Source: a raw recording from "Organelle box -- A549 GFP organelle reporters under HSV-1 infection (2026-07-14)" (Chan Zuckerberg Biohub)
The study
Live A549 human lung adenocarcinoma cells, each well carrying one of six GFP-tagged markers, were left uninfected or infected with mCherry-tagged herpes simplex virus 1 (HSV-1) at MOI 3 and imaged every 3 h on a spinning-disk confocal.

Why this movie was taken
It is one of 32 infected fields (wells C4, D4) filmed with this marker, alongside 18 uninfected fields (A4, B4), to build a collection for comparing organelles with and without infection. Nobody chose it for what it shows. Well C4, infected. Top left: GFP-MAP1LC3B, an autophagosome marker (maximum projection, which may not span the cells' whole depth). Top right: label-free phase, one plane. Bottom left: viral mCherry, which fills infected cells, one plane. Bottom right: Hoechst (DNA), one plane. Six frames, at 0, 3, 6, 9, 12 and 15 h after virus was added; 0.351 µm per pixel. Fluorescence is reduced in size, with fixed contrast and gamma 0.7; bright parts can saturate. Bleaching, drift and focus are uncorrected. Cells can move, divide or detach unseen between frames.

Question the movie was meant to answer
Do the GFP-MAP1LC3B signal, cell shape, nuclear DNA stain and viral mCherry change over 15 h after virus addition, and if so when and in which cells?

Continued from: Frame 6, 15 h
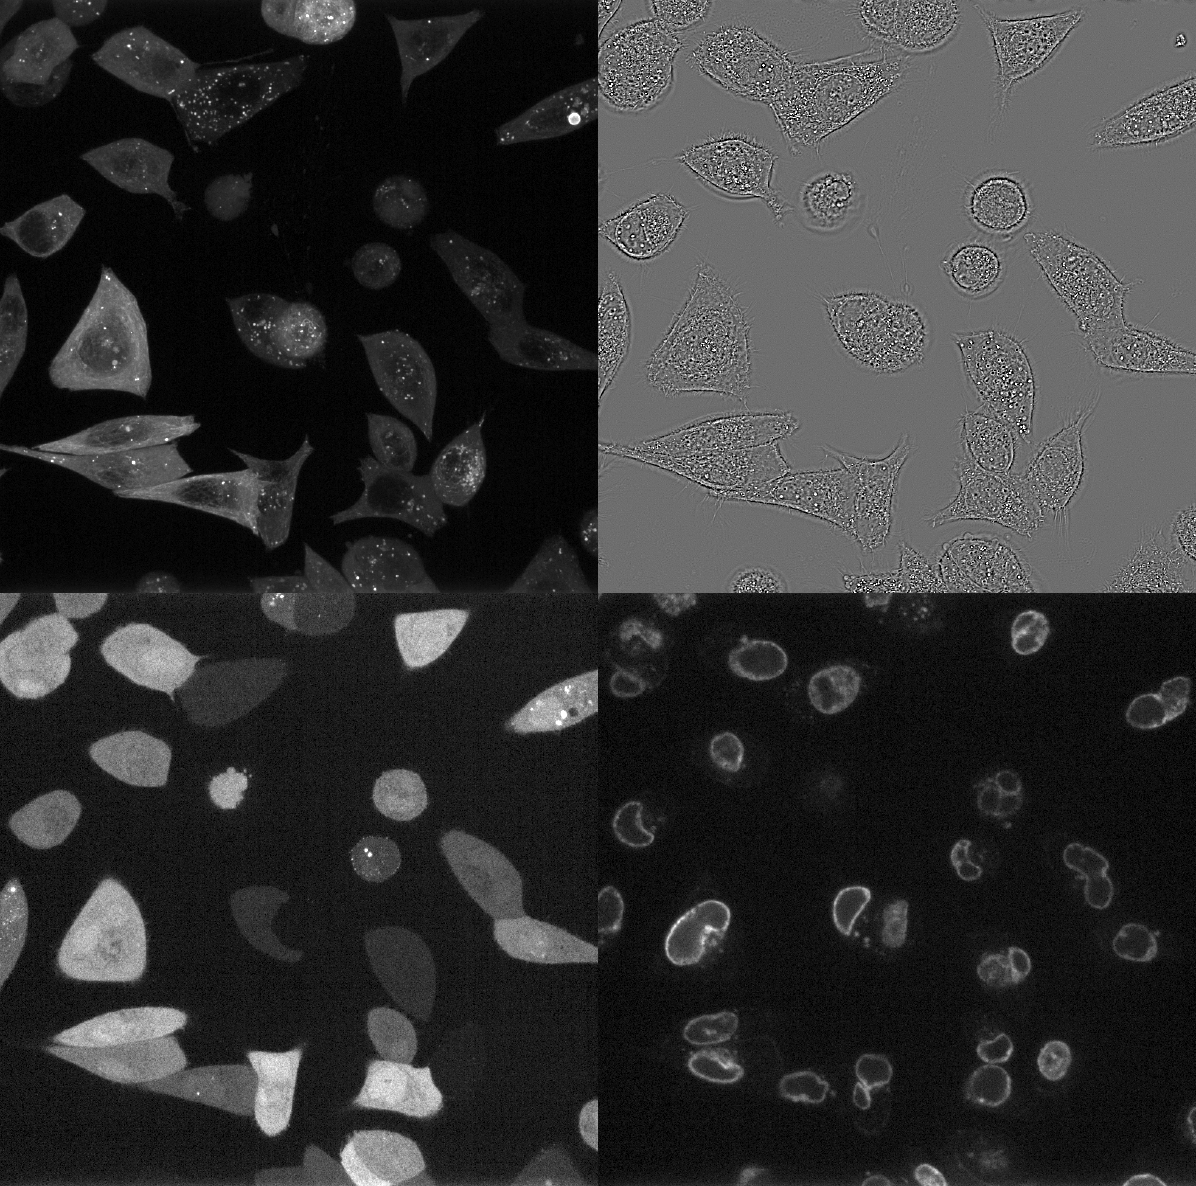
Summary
Incoming HSV-1 first makes the cell population contract, then takes over host nuclei cell by cell until almost every cell expresses virus. At 0 h, spread A549 cells carried diffuse LC3B, puncta and some filaments, with no mCherry. By 3 h one cell expressed mCherry, but many negative cells had already rounded; cell-covered area fell from 58% of the field at 0 h to 34% at 6 h without loss of nuclei, while uninfected fields spread. Positive cells reached about thirteen at 6 h and twenty-five at 9 h, and by 15 h only one was clearly negative. Host DNA in positive cells withdrew into rims, crescents or lobes, as expected if viral replication compartments fill the nucleus [PMC6832731], though no marker here shows those compartments. Several rounded cells re-spread, while one blebbed at 12 h and had probably begun dying by 15 h. Nuclear number was the same at 15 h as at 0 h, whereas it rose in both uninfected fields, suggesting that proliferation stopped. LC3B puncta rose and fell in individual cells but were sparser in strongly positive ones by 12–15 h. Lipidation and lysosomal clearance both set puncta number, so the direction of flux remains unknown.

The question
Largely answered. mCherry is absent at 0 h, in one cell at 3 h, then spreads and brightens through 15 h. The DNA stain changes with it, from filled, textured nuclei to rims, most convincingly at 9–15 h; uninfected nuclei stay filled, and in the central pair only the newly positive cell's nucleus becomes rimmed at 12 h. Cell shape changes from 3 h, mostly before detectable mCherry, and is partly reversible. Two other infected fields, one from another well, also contract by 3 h and two uninfected ones do not, so contraction goes with the inoculum rather than routine handling. LC3B has no single course. An early fall in puncta also occurs in uninfected cells; from 12 h, strongly positive cells hold about half the puncta density of negative or faint ones, with exceptions. Total marker also dims late, more than in uninfected fields. These are a few fields, not independent experiments, and focus and bleaching limit comparisons of DNA-stain brightness.

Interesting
1. Cells contract before detectable mCherry, and some re-spread while expressing it. This could be a transient response to entry, early viral proteins or other inoculum components. I am confident of the sequence and of the difference from uninfected wells, not the cause. Compare UV-inactivated virus and virus-free inoculum with faster imaging of adhesions and actomyosin.

2. Some positive nuclei progress from indented or elongated outlines (9 h) to adjoining lobes (12–15 h), notably the upper of the paired cells at right and the right-edge cell. Replication compartments may deform a weakened lamina; in other work, HSV-1 US3 modifies lamin A/C [PMC12676521]. Moderately sure of the shape, since single planes could mislead. Image lamin and ICP8 in three dimensions, with and without polymerase inhibitor or viral US3.

3. Late or negative cells are richer in LC3B puncta than strongly positive ones, as in the upper-left neighbour, the central pair and the spindle cell; two other infected fields show broadly the same ordering. Autophagy might delay infection, advancing infection might reduce puncta, or late cells might accumulate uncleared ones. Moderate confidence in the pattern, low in the cause: there are few cells, and some strongly positive ones keep puncta. Track puncta against mCherry onset across all 32 fields, then test ATG5 loss, bafilomycin and a virus unable to bind Beclin 1.

